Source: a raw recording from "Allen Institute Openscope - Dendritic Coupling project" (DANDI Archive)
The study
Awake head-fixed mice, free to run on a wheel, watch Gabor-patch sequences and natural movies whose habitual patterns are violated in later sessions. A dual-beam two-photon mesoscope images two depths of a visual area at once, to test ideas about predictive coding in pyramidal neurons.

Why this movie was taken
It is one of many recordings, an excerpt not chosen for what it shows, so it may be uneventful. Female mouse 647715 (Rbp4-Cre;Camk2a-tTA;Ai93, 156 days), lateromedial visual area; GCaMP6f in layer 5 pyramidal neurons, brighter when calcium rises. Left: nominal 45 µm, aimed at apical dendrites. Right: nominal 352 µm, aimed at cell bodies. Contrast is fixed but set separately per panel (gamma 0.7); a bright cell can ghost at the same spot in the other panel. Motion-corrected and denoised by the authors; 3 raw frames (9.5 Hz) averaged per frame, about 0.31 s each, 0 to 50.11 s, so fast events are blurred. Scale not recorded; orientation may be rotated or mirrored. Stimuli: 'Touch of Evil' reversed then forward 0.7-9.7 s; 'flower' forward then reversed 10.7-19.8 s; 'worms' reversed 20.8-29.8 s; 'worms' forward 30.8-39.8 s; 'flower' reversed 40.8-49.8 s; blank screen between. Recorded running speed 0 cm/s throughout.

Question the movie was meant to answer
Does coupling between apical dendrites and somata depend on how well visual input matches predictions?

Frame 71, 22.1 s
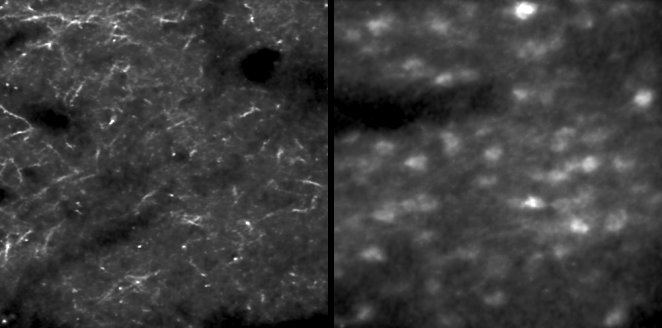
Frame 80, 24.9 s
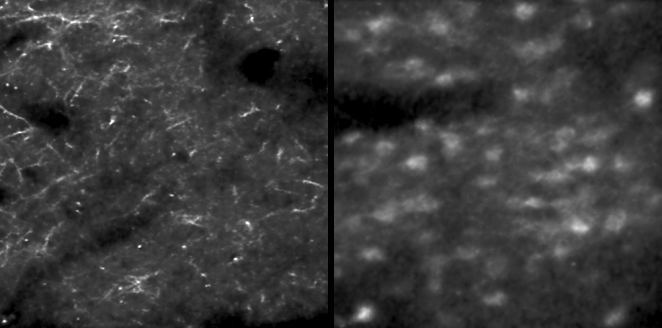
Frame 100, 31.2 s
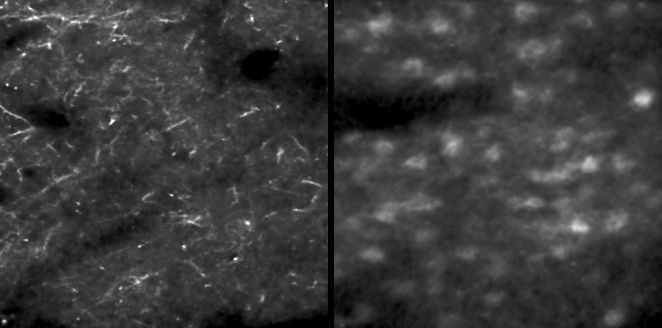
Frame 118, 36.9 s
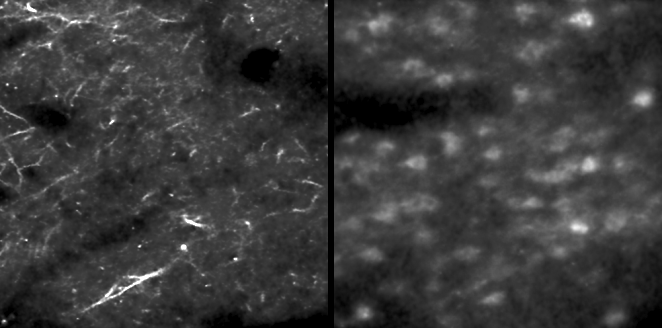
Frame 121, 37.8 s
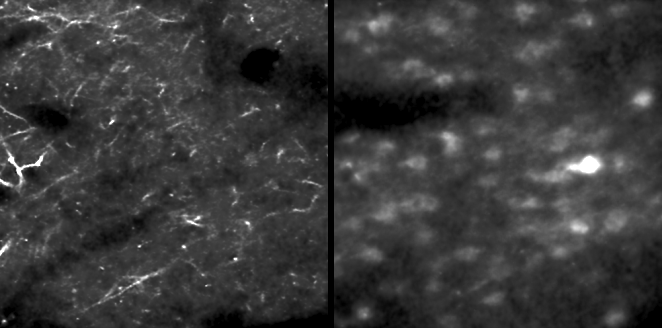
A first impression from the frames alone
Possible mirror-time replay in 'worms' as well as 'flower'. The notes report mirrored responses only for 'flower'. In 'worms', reversed runs 20.8-29.8 s and forward 30.8-39.8 s, so paired times for one image should sum to about 60.6 s plus twice the response delay. Several events come close. The tapered patch is active at 22.4-22.7 s and again at about 37.2-38.4 s. Left-edge tuft segments are active at 22.1-22.4 s and the left-edge fork at 37.5-38.4 s. A soma below the large vessel fires at 24.9-25.2 s and one at 35.0-35.6 s. The small soma below the vessel's tip fires at 24.0 s and looks slightly raised at 36.9-37.2 s. If the same cells are involved, layer 5 cells and tuft branches may follow image content in both orders for a second clip. Against this, the compact right-hand soma (22.1-22.7 s), the top-edge soma (21.7-22.1 s) and the upper-left tuft branch (27.1 s) do not return at their mirror times. Some left-edge segments also differ between the two passes, and chance matches are possible when many events are compared.

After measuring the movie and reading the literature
Mirrored responses to 'worms' clip: not established
Of four 'worms' event pairs that seemed to recur in mirror order when the clip ran backward, only one is the same cell at a plausible delay, and across all cells the match is weak and not clearly better than chance, though a small real effect cannot be excluded.

The first reader suspected that layer 5 cells and tuft branches follow image content in both orders for 'worms', as for 'flower'. A cell driven by one image should then fire at elapsed times that add to 9 s plus twice the response delay.

What cannot be done comes first. The excerpt has one pass per order, so trial-to-trial repeatability is untested. Two results lean towards the reader: the best worms match lies at the true mirror centre, and worms is not statistically different from flower.

The transients are real and registration is stable, but only 1 of 4 listed pairs holds. The 'soma below the vessel' is different cells. The left-edge tuft events are different branches: the fork is silent in reverse, and the two activity maps correlate at 0.08, against 0.95 for the fork with itself. The tapered patch would have to respond before the image, though blur makes that uncertain by a few tenths of a second, and its late peak merges with a bright neighbour. The vessel-tip soma holds, with a 0.3 s delay. Two unlisted somata are possible pairs.

Across somata the worms mirror is weak: p 0.083-0.094, 0.255 with another ROI set, 0.026-0.080 in a first version. Seven of 32 mismatched clip pairings score as high, and 3 of 7 somata coincide where 1.8 are expected. Flower in the same movie passes (z 3.5-4.0; 6 of 8, p 0.011), but its mirroring is weaker across days. Planted mirroring was reliably found in four of seven cells, not in two, so a small minority would escape.

Three days later, in the same field (soma registration r 0.90), worms mirroring within the session was absent (z -2.07) and the candidate cells gave no clear reversed response at the matching time. The flip point inside those clips is unknown. Soma (126,89) fired in 2 of 2 passes that began reversed and 0 of 2 that began forward, the opposite of order tolerance, but it is one chosen cell. Same-order worms was itself weak across days (z 1.43 and 0.80), so worms may drive these cells poorly (inference).

My reading is mostly chance pairing, with one to three possible order-tolerant somata in one mouse and no shown tuft involvement. The cause is untested, and 'replay' does not fit stimulus-driven periods. The record reports nothing on this. The nearest opened paper, PMC10619982, shows that cortical movie selectivity largely survives frame scrambling, so some order tolerance would be unsurprising.

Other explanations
(a) A real minority of somata follows image content in both orders (about 25%). For: (130,149), (314,29), perhaps (298,160); the best centre is the true one; cross-day opposite-order pairings lean positive (z 1.56 and 1.27, p 0.07 and 0.11). Planted mirroring was reliably found in 4 of 7 cells but not in 2 of 7, so a minority would be missed. Against: inside the wrong-clip spread; three days later (130,149) has no reversed event, (314,29) only small ones (z27 or less) off the matching time, and (298,160) only z8 at 4.0 s and z38 at 8.0 s.

(b) Order- or onset-locked responses. For: (126,89) fires in 2 of 2 passes that begin reversed (4.4 and 4.9 s) and 0 of 2 that begin forward; (314,29) and (298,160) repeat at matching forward-start times on two days; (202,200) fires about 1.6 s after onset in both orders. These are four chosen cells. Against as a population rule: direct rev-fwd correlation is z 0.79.

(c) Worms drives this population weakly. For: same-order worms across days is only z 1.43 and 0.80, against about 3.5-3.7 for flower and 'Touch of Evil'. Against: repeats in (b).

(d) Crosstalk or neighbour light. Seen near 37 s; removing 4 such ROIs lowers worms only from p 0.094 to 0.136, so it is a part, not the whole.

(e) Stimulus-free replay: untested, and the term does not fit, since both passes are stimulus periods.

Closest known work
PMC10619982 (opened, passages) is nearest: 'Touch of Evil' shown in order and scrambled; visual-cortical selectivity largely survives scrambling. Same: asks whether image content or order drives responses. Differs: spikes, scrambled not reversed, no tuft imaging.

PMC8397750 (opened, passages): mouse V1 neurons give sparse episodes at fixed times of a repeated movie, with gain unstable over weeks. Same: sparse time-locked movie responses. Differs: V1; my terms found no reversed playback.

PMC10860604 (opened, passages): somata and apical dendrites, Gabor violations and counter-flow; no natural movies seen in the passages.

PMC6974354 (opened, passages): layer 5 soma-tuft coupling in V1; playback order not addressed in the passages.

PMC10192216 (not opened): earlier dataset descriptor.

Left as new: nothing established. No paper found in these searches plots forward against reversed movie responses in LM layer 5; that is a limit of the search, not proof of absence.

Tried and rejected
Tuft mirror test: worms z 1.53, p 0.072 on 11 ROIs, p 0.11-0.77 in the first version. Wrong-clip tuft pairs reached p <0.001 and same-order-only movies gave tuft mirrored p 0.03-0.05, so the tuft null is too lenient.

Limits of the positive control: one wrong-clip pairing had r 0.354 and z up to 3.31, close to flower. Flower mirroring is strong in the main movie but weaker elsewhere: across days z 0.70 and 0.88, within P159 z 1.31 or 1.90 (p 0.092 or 0.034) for somata, though z 4.15 for its tuft ROIs; main-movie tuft flower is only p 0.17. Dropping its two best cells leaves p 0.034. 'Touch of Evil' in mouse 621603 shows no mirroring (z 0.52).

Too sparse: rec_15984294 (3 somata), rec_15984488 (6 active; its forward-forward mirrored p 0.002 must be chance or artefact). rec_15983858: same-order flower repeats z 4.8-8.4, mirrored about 0 in somata.

Processing: the authors' denoising may spread signal in time (inference) and 3-frame averaging blurs by 0.3 s, so delays are uncertain by a few tenths of a second and the tapered patch's negative delay is not absolute. Fixed contrast saturates some cells. Neither could create a mirror 5-14 s apart. Excerpting to one pass per order could make chance pairs look meaningful.

